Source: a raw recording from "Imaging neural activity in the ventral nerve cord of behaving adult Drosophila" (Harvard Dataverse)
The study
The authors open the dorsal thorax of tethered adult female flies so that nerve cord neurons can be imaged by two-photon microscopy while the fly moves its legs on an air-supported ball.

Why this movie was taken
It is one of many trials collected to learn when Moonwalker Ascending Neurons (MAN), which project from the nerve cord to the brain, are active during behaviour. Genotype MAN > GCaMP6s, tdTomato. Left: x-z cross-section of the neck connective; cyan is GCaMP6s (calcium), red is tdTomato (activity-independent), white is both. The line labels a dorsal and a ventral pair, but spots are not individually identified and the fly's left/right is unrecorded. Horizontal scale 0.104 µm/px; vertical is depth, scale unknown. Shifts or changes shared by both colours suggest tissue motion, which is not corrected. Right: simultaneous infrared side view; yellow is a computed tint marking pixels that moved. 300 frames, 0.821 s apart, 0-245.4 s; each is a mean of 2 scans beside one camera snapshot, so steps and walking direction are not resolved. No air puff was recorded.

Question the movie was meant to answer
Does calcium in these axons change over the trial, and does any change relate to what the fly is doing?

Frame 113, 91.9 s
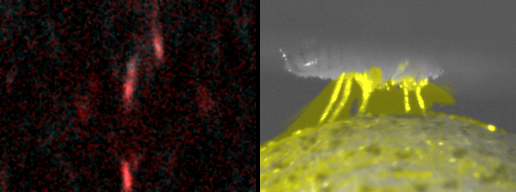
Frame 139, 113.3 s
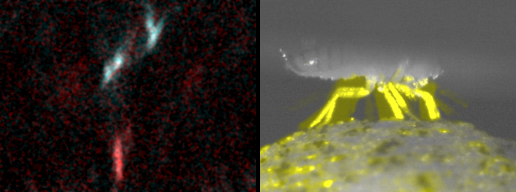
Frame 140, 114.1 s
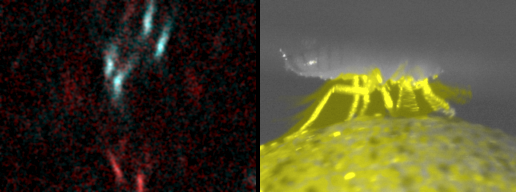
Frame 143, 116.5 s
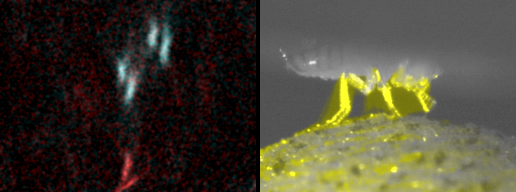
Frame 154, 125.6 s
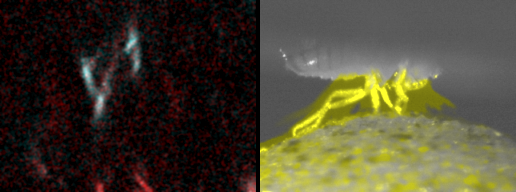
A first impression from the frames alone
The two motion-separated copies of the same axon differ in GCaMP6s:tdTomato balance, which may expose sub-frame calcium or a position effect. Each frame averages two scans, so a doubled axon probably shows the same axon at two moments. The copies are not always equal. At 174.8, 210.1 and 221.6 s the copies displaced toward the deeper shallow axon's side look richer in GCaMP6s, and their partners richer in tdTomato, in both axons. At 62.4, 128.0 and 188.8 s this is clearest in the deeper shallow axon. Several of these frames fall in dips or at a recovery, when calcium is changing. Two explanations compete: calcium changed between the scans, or the ratio depends on where the tissue sits (tilt, depth, chromatic offset, detection falloff). The repeated same-side bias favours a position effect or a link between cord displacement and firing. A large drop between successive scans would be too fast for GCaMP6s, but a rise is plausible. The notes treat the copies as equivalent, so this affects every ratio reading taken from split frames. At 160.9 s the copies look nearly equal.

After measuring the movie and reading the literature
Doubled nerve-fibre images may catch rising calcium
When a fly's nerve cord shifts between the two quick scans averaged into one movie frame, each nerve fibre appears twice, and in about half of the frames where calcium is rising the two copies clearly differ in colour, probably because they show the fibre earlier and later in the rise.

Two limits come first. The decisive test, unaveraged scans in known order, cannot be run here. And a control I expected to be inert was not.

Each frame averages two scans, so when the nerve cord moves between them each axon is drawn twice. The first reader saw that the copies can differ in calcium reporter relative to reference dye, and asked whether calcium or position is responsible.

I measured 35 cleanly doubled frames. Some inequalities are real: the two axons' differences correlate (r = 0.48, p = 0.004). The same-side bias is not: the mean difference is zero (p = 0.90). Of the six named frames, three have both axons leaning the same way and three have them opposed. Since these axons otherwise track at r = 0.98, the opposed frames are best read as noise or distortion within a scan.

Large differences gather where calcium is rising, judged from neighbouring frames only. Both axons differ the same way, by at least 0.15 log units, in 5 of 8 rising frames against 4 of 27 others; in a second animal, in 6 of 10 against 0 of 6. A third animal gives 1 of 5 against 0 of 20 in one trial, and an unusable trial with the opposite trend. The relation survives controlling for dimness. Frame 136, between a red and a cyan frame, is the clearest example. I chose the rise test after seeing the main movie's table, so the second animal is the fairer check.

A fixed position effect does poorly. Frames without a rise show no side bias even when copies are far apart, and single-frame ratios do not follow shifts.

Several results go against a simple calcium reading. Seven of 18 rising frames in the two flies lack a clear difference, and two strong rises have the axons opposed. In the main movie, copies of the deep reference-rich axons also differ more in rising frames (six frames), although their overall ratio hardly changes during large rises. That could be weak deep-axon calcium, noise in a dim signal, or an optical effect shared by the frame.

I put 70% on the copies being successive moments of a calcium rise. What is seen is the inequality and its link to rises in two flies; the cause and the order of the copies are inferred. Averaging two scans is what creates the doubled image, so the phenomenon exists only in the processed movie. The source paper already reports synchronous dMAN transients linked to leg pushes, and cord motion; the nearest method paper I opened uses scan timing to go below the frame interval. What remains is a caution: ratios in doubled frames at calcium onsets may be mixtures, while most steady doubled frames can be treated as equal within noise.

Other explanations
1. Fixed position effect (tilt, depth, detection, chromatic offset), about 5% as main cause. Predicts a side bias in steady frames. Against: no bias overall; 27 non-rise frames mean -0.008 +/- 0.027, 11 left-rich; no relation to split distance (rho = -0.02), and 9 non-rise splits of 20 px or more range only -0.23 to +0.18. Single-frame ratio vs lateral shift r = -0.08, 0.00; vs depth r = -0.11, -0.15, n.s.; colour offset <0.03 px. For: a borderline relation of single-frame level to x (r = -0.18, p = 0.06).
2. Frame-wide optical effect at rise frames (the section moving out of plane or signal spread at the moment of a push), about 15%. For: deep-pair differences above. Against: split distance is no larger in rise frames (17.6 vs 18.8 px, p = 0.77); deep and shallow signs disagree at f96 and f214.
3. Noise and within-scan distortion: about 85% for f77, f157 and f231, where axons oppose; about 10% as the cause of the rise-frame excess, since equally dim non-rise frames do not show it.
4. Cord displacement direction linked to firing, about 10% as an addition: left copy richer in 5/8 and 7/10 rise frames, within chance. Red x shift vs ratio change: fly2 rho = -0.20, p = 0.0005; fly1_1620 -0.19, p = 0.0007; main -0.06, p = 0.29; fly1_1606 -0.07, p = 0.23.
5. Clipping or gamma, <5%: little clipping; doubled frames are not shifted in ratio from neighbours (-0.006, p = 0.77).

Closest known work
PMC6197219 (source, opened): same neurons and preparation; synchronous dMAN transients and cord motion. Differs: nothing on copy-to-copy ratios.
PMC6823504 (opened, passages; nearest in idea): voxel timing gives response filters faster than the frame rate, including GCaMP6s at 2 Hz. Differs: uses known scan times and stimuli, not motion-separated copies.
PMC9518861 (opened, passages): two-channel motion correction assuming both channels share the artefact. Differs: not about averaging scans across a calcium change.
PMC4777388, PMC12214772, PMC10076225 (abstracts only): alternative to frame averaging; motion confounds in a moving animal; ascending neurons encode behavioural state. None concerns this effect.
Left as new: only the practical caution that copies in rise frames of these averaged movies can carry unequal ratios.

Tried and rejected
Constant side bias: rejected. Position dependence in single frames and chromatic offset: none found. Split distance: not a predictor. Low ratio alone: rejected in main (p = 0.001), weaker in fly2 (p = 0.07, only 4 comparison frames). Falling calcium: no large differences. Deep pair as inert control: failed, see best explanation. Positive control: synthetic doublets recovered, r = 0.91-0.97 in four movies, though fly1 had at most one large true difference. "Followed by a higher ratio" as support for the agreeing named frames: dropped, because the disagreeing frames are followed by one too. Scan order: not recoverable from averaged frames.

